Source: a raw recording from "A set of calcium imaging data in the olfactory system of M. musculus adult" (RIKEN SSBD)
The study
In vivo two-photon GCaMP imaging of adult mouse sensory neurons, their axon terminals in glomeruli, and mitral/tufted cells, comparing activity during different nasal airflow and odor dilutions.

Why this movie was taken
It is one of many recordings comparing airflow patterns and odor dilutions. It shows olfactory bulb mitral/tufted cells (dendrites in glomeruli, inferred); GCaMP variant not recorded. Odor: amyl acetate 1:10000 (inferred from label). Airflow: one artificial sniff per 0.6 s (inferred). Both panels show the same 509 x 24 µm strip, 0.66 µm per pixel, enlarged 3x. Top: gray fluorescence, lightly smoothed. Bottom: dF/F against the mean of 41-46 s, 4 µm blur: black no change, red +30%, yellow +80%, white +150% or more, blue -25%, cyan -50%. 188 frames, 0.106 s apart, each the mean of 3 scans, cover 41.0-60.8 s of a 315 s recording. Stimulus times are not recorded; the first of six odor presentations is inferred at about 48 s. No motion or bleaching correction; detector offset not subtracted.

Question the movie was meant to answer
Does mitral/tufted cell calcium change during periodic airflow and odor, and if so, where and with what timing?

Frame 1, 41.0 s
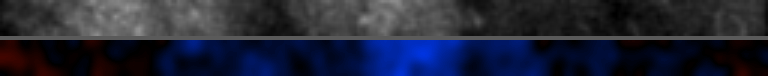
The strip crosses what is probably the glomerular layer of the olfactory bulb, where mitral and tufted cells spread their apical dendritic tufts. Each glomerulus collects axons from sensory neurons expressing one odorant receptor. Their glutamate excites the tufts, while periglomerular and short-axon cells restrain them. Calcium enters the dendrites through glutamate receptors and voltage-gated channels, so GCaMP brightness follows input and firing with a lag. From other work, many olfactory sensory neurons also respond to airflow pressure, so sniffing alone can drive some glomeruli. The experiment asks how artificial sniffs, here probably one per 0.6 s, and dilute amyl acetate shape this activity.

At this moment, before the inferred odor onset, the tufts are in baseline activity. Brighter neuropil patches separated by dimmer gaps fit neighboring glomeruli, though resting brightness also reflects expression and depth. One domain about 65 µm wide, near the middle of the strip, sits roughly 15–20% below its own 41–46 s average, with weaker dips beside it and slight elevation at one end. Because the reference includes this moment, the dip suggests that this probable glomerulus will be more active within the next seconds, perhaps with airflow or spontaneous bursts. It need not mean inhibition; a small focal shift could also contribute.

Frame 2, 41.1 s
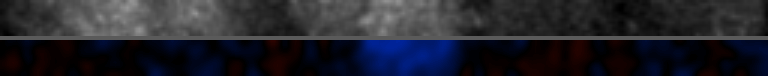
The probable glomerulus near the middle of the strip stays in its low-calcium phase, while the tissue around it sits close to its own baseline. Its tufts remain below their 41–46 s mean, only slightly less so than 0.1 s ago, and the low signal now ends sharply at both edges of the same roughly 65 µm domain. That persistence and confinement fit one glomerular unit, in which sister mitral and tufted dendrites share sensory input and local inhibition and so tend to rise and fall together.

The weaker dips in neighboring tissue have mostly faded to patchy values around zero, and so has the slight elevation at one end. One sample cannot separate these from noise or a small movement of the brain, so I would no longer read them as activity of neighboring glomeruli. No calcium transient is visible yet, and a sniff-locked rhythm cannot be judged from a sixth of the inferred 0.6 s cycle.

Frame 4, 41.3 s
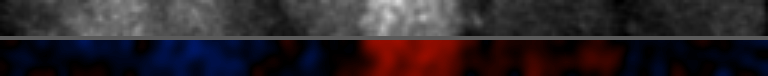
The tufts of the mid-strip glomerulus have switched from their low-calcium phase to a shared calcium rise, well before the inferred odor onset. Their GCaMP signal climbs from about 10% below its 41–46 s mean to about 10% above it within one 0.1 s sample, then a little further, to roughly 13% above. The whole domain rises together within unchanged edges and its fine texture does not move sideways, while the tissue just beside it stays near zero, which makes movement an unlikely cause and supports the earlier reading of a trough between active phases. Sister mitral and tufted cells probably received a synchronous glutamate volley, perhaps from airflow-sensitive sensory axons, although a spontaneous glomerular burst would look the same.

Dimmer tissue on one side rises weakly at the same time, then becomes patchy; it may be another glomerulus sharing the drive. The brighter glomeruli on the other side sit slightly below their mean, too weakly to claim inhibition. One rise cannot establish sniff locking.

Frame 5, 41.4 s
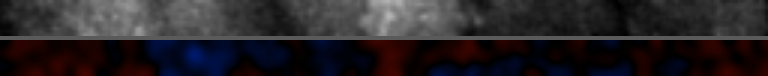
The mid-strip glomerulus has already lost most of its shared calcium elevation. Its GCaMP signal drops from roughly 13% above its 41–46 s mean to about 2% above within one 0.1 s sample, leaving a weak excess at one edge. If this is dendritic calcium, the excitatory volley was brief, and clearance plus local inhibition are returning the tufts toward rest. The fall is quick but not too quick for a fast indicator: GCaMP6f decays over about 0.15 s in cortical neurons in vivo [PMC7378796]. The variant here is not recorded, and a slower one would struggle to follow. A small shift in depth, with breathing or heartbeat, could still dim the glomerulus without moving its texture sideways, but the gap tissue beside it holds steady.

The dimmer neighboring tissue loses its weak rise at the same time, which fits either shared drive or shared movement. The smaller of the brighter domains on the other side stays about 5% below its mean; inhibition is possible but unproven. A full cycle has not yet been seen.

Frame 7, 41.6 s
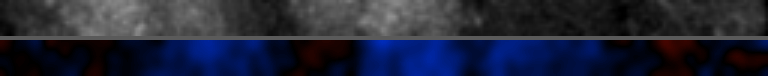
The mid-strip glomerulus has returned to its low-calcium phase, so its tufts have gone from trough to peak to trough in about 0.6 s. GCaMP signal falls quickly from near the mean to roughly 10% below it, then deepens slightly, again across the whole domain. This spacing is close to the inferred 0.6 s sniff and would fit airflow-driven excitation followed by calcium clearance and local inhibition. One cycle cannot establish locking, and the mouse's own breathing could move the tissue at a similar rate.

The dimmer tissue on one side falls in parallel, so it may share the drive. In the smaller brighter domain on the other side, the dip was already present and now deepens to nearly 10% together with the mid-strip trough. Its tufts therefore seem to have missed this one peak rather than to follow a different phase. Tissue between these two domains stays near its mean, which argues against uniform dimming but not against uneven effects of a depth shift.

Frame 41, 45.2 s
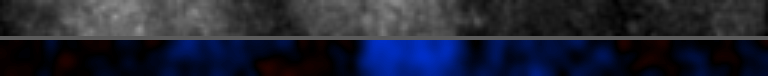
The mid-strip glomerulus has completed about six cycles since the last note, at 0.60 s each, with no sustained change in its calcium before the inferred odor onset. Its GCaMP signal swings between 10–16% below its mean and 6–17% above, so the rhythm is regular but each volley differs in strength. This regularity makes sniff-driven tuft excitation likely. Breathing-linked depth shifts explain it less well, because tissue just beside the domain hardly changes and because the same glomerulus loses this 0.6 s rhythm when the study replaces sniff pulses with continuous airflow, although the pump itself could also move tissue.

The dimmer neighboring tissue cycles with the mid-strip glomerulus, a few hundredths of a second ahead of it, which is less than one sample. The smaller of the bright domains on the other side, together with the dim tissue flanking it, also cycles nearly in step, to 5–10% above its mean in most cycles. It therefore probably shares the drive. The outer bright domain barely changes. Glomeruli thus differ mainly in how strongly the same rhythm drives their tufts, which would fit receptor-dependent sensitivity to airflow.

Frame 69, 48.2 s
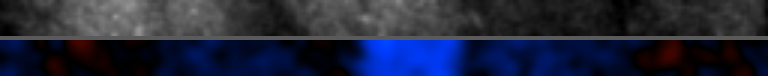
The mid-strip glomerulus keeps its 0.6 s rhythm, but its last peak here is much weaker, with no odor response yet. Its tufts still reached 7–13% above their 41–46 s mean in the cycles up to 47.4 s. Near 47.9 s they rise only to about that mean, then fall to almost 30% below at 48.2 s, the deepest trough so far. The glutamate volley may be weaker or local inhibition stronger, although one cycle could be chance and a slow depth shift could lower both peak and trough. Only about 0.2 s has passed since the inferred odor onset, so odor suppression cannot be claimed.

The smaller bright domain has its own strong and weak cycles: it rose to about 15% above its mean near 45.5 and 46.7 s, but at the weak mid-strip peak it averages only 5%, with a small focal elevation. Its strong cycles do not coincide with those of mid-strip, so each glomerulus probably has its own fluctuating gain on a shared sniff rhythm. The dimmer neighboring tissue rises slightly early again, and the outer bright glomerulus stays within a few percent of its mean.

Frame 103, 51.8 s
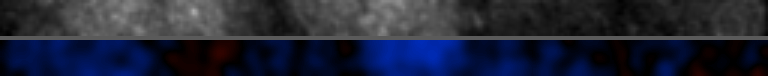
The odor has probably arrived, and the outer bright glomerulus gives by far the strongest response so far. Its tufts, which had barely followed the sniffs, start to rise at 48.8 s, pass +100% within 0.2–0.3 s and reach at least +150%, the top of the scale, at 49.1 s. The signal falls to about +40%, rises again to +50% at 49.6 s on the next sniff, and is back at baseline by 50.0 s. Sensory axons carrying a receptor sensitive to amyl acetate probably drive it. The whole domain, more than 100 µm across to the strip's end, brightens inside a sharp edge, and its texture does not shift.

The smaller bright glomerulus and the mid-strip glomerulus join slightly later, at their sniff peaks. Here the second sniff is the stronger: about 45% then 55% in the smaller one, and 28% then 42% at mid-strip. Mid-strip still peaks at 28% and 19% on the next two sniffs, with shallower troughs than usual, before regaining its ordinary swing by 51.2 s.

The dim tissue beyond mid-strip does the reverse. It stays 3–8% low and skips its peaks from 48.8 to 50 s, which would fit lateral inhibition. Afterward, the outer glomerulus sits about 10% below its mean, still 7% at 51.8 s. Recurrent inhibition or reduced sensory drive could cause this rebound suppression.

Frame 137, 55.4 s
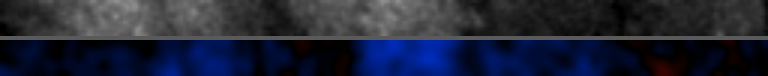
The odor-excited glomeruli have returned to sniff-paced baseline activity. The outer bright glomerulus, which gave the largest odor response, recovers from its suppression: its tufts move from about 7% below their mean at 52 s to within 2% by about 53 s. A return within roughly 3 s fits a decaying inhibition or recovering sensory drive better than bleaching. It then keeps only a faint rhythm.

The mid-strip glomerulus still cycles at 0.6 s, between 13–21% below its 41–46 s mean and 4–12% above. Its weakest peak, near 52.7 s, and its deepest troughs, near 53.0 and 53.6 s, fall in the first two seconds. This could be a mild after-effect of the odor or ordinary variation, since a weak cycle also preceded it. By 54.5–55.1 s its peaks are back at about 12%.

Tufts in the smaller bright glomerulus also dip, to about 5–10% below their mean between 52.3 and 53.1 s, then cycle again to about 10% above by 54.5 s. The dim tissue beyond mid-strip, which had lost its peaks during the odor, has clear ones again at 52.7 and 53.2 s. It runs slightly ahead of mid-strip, by less than one sample. Its return supports a real, temporary suppression there.

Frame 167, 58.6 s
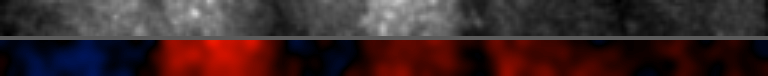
The glomeruli continue their sniff-paced baseline, with strength that still varies from cycle to cycle and no second odor response. Tufts at mid-strip swing between 11–26% below their mean and 8–16% above, every 0.6 s.

Tufts in the smaller bright glomerulus reach about 15% above their mean at 56.3 s and 18% at 58.6 s. These are strong cycles for its baseline but only a third of its odor response, and comparable peaks occurred before the odor. A late odor effect is therefore not needed; a variable sensory volley or local inhibition would do. The rise includes the dim tissue flanking it, which cycles with it throughout and probably belongs to the same glomerulus. Its timing wanders: it peaks after mid-strip at 58.2 s, then rises before it at 58.5 s. A bright spot sharpens with the rise, so local calcium in one process or a small focus change may contribute.

The larger outer glomerulus, near its mean again, carries a faint rhythm of about 3% that peaks roughly 0.2 s after mid-strip, a third of a cycle. Delayed input, suppression by the sniff or a tilting focal shift could produce that lag. In other recordings some mitral and tufted cells are suppressed by inhalation of clean air alone [PMC6597857].

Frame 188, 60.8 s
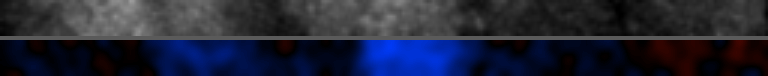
The mid-strip glomerulus ends the movie in the same 0.6 s baseline rhythm it had before the odor. Its last peaks, at 60.0 and 60.5 s, reach only 7–9% above its mean, and its troughs lie about 20% below, so it is slightly weaker than at 59.2 s but within the range seen earlier. The repeated swing fits sniff-driven glutamate volleys. Each fall, about 13% per 0.1 s sample, is slower than the outer glomerulus's fall from its odor peak, so this indicator can follow it without help from movement.

Tufts in the smaller bright glomerulus still peaked 11% above their mean at 59.3 s, then stay between 10% below and about the mean, only weakly rising when mid-strip peaks. Less sensory input, more local inhibition or tissue leaving focus could explain the decline.

The larger outer glomerulus has recovered fully from its post-odor suppression, averaging its original level. It again rises by about 4% as mid-strip falls, keeping its lag. Dimmer tissue beyond mid-strip rises and fades slightly early once more. The same sniff rhythm thus reaches several glomeruli at different strengths and times, both before and after the odor.

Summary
In olfactory bulb glomeruli, sensory axons excite mitral and tufted dendrites while local interneurons restrain them, and GCaMP reports the resulting calcium. From 41.0 to 60.8 s, the mid-strip glomerulus, about 65 µm wide, cycled every 0.60 s, usually from about 15% below its 41–46 s mean to about 10% above. A smaller bright glomerulus and dim tissue beyond mid-strip cycled more weakly and nearly in step. Sniff-driven glutamate volleys probably caused this.

The odor response began at 48.8 s in the outer bright glomerulus. Its tufts reached at least 150% above their mean at 49.1 s, about 50% on the next sniff, and baseline by 50.0 s. The smaller bright glomerulus peaked at about 45% and 55%, and mid-strip at 28%, 42%, 28% and 19% on successive sniffs. Dim tissue beyond mid-strip lost its peaks from 48.8 to 50 s. The outer glomerulus then sat about 10% below its mean and recovered by about 53 s.

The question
Yes, with limits. Mitral/tufted calcium changes with the sniff rhythm, most strongly at mid-strip, and with a brief odor response, most strongly in the outer glomerulus, which barely follows the sniffs beforehand. In the continuous-airflow recording of the same field, the 0.6 s rhythm nearly disappears, whereas the outer glomerulus still responds at 48.6–49.9 s, again in two peaks. Airflow therefore probably sets the baseline rhythm, and the odor adds to it. The two peaks need not come from sniffing, since the odor itself may be pulsed. Stimulus times are not recorded, each condition is one trial here, and depth shifts are not excluded, so neither cause is proven.

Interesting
1. The outer glomerulus responded most to odor and least to airflow; mid-strip did nearly the opposite. Sensory neurons may differ separately in sensitivity to amyl acetate and to airflow. The pattern is secure in this trial, its cause is not. Compare all six presentations, several dilutions and clean air, and image sensory terminals alongside tufts.

2. The outer glomerulus answered its first sniff most, while the smaller and mid-strip glomeruli answered the second more. After the odor, the outer one was suppressed for about 3 s, which the continuous-airflow trial does not show. Fast adaptation or recurrent inhibition in strongly driven tufts could explain both. Confidence is high for the pattern, low for the mechanism. Record odor concentration at the nose and block GABA receptors locally.

3. Dim tissue beyond mid-strip stayed 3–8% low during the odor. Lateral inhibition could do this, although strong lateral inhibition reached mitral and tufted cells from only about 5% of tested spots in one survey [PMC6367436]. Confidence is moderate for the dip, low for the cause. Stimulate the outer glomerulus alone and watch this tissue.

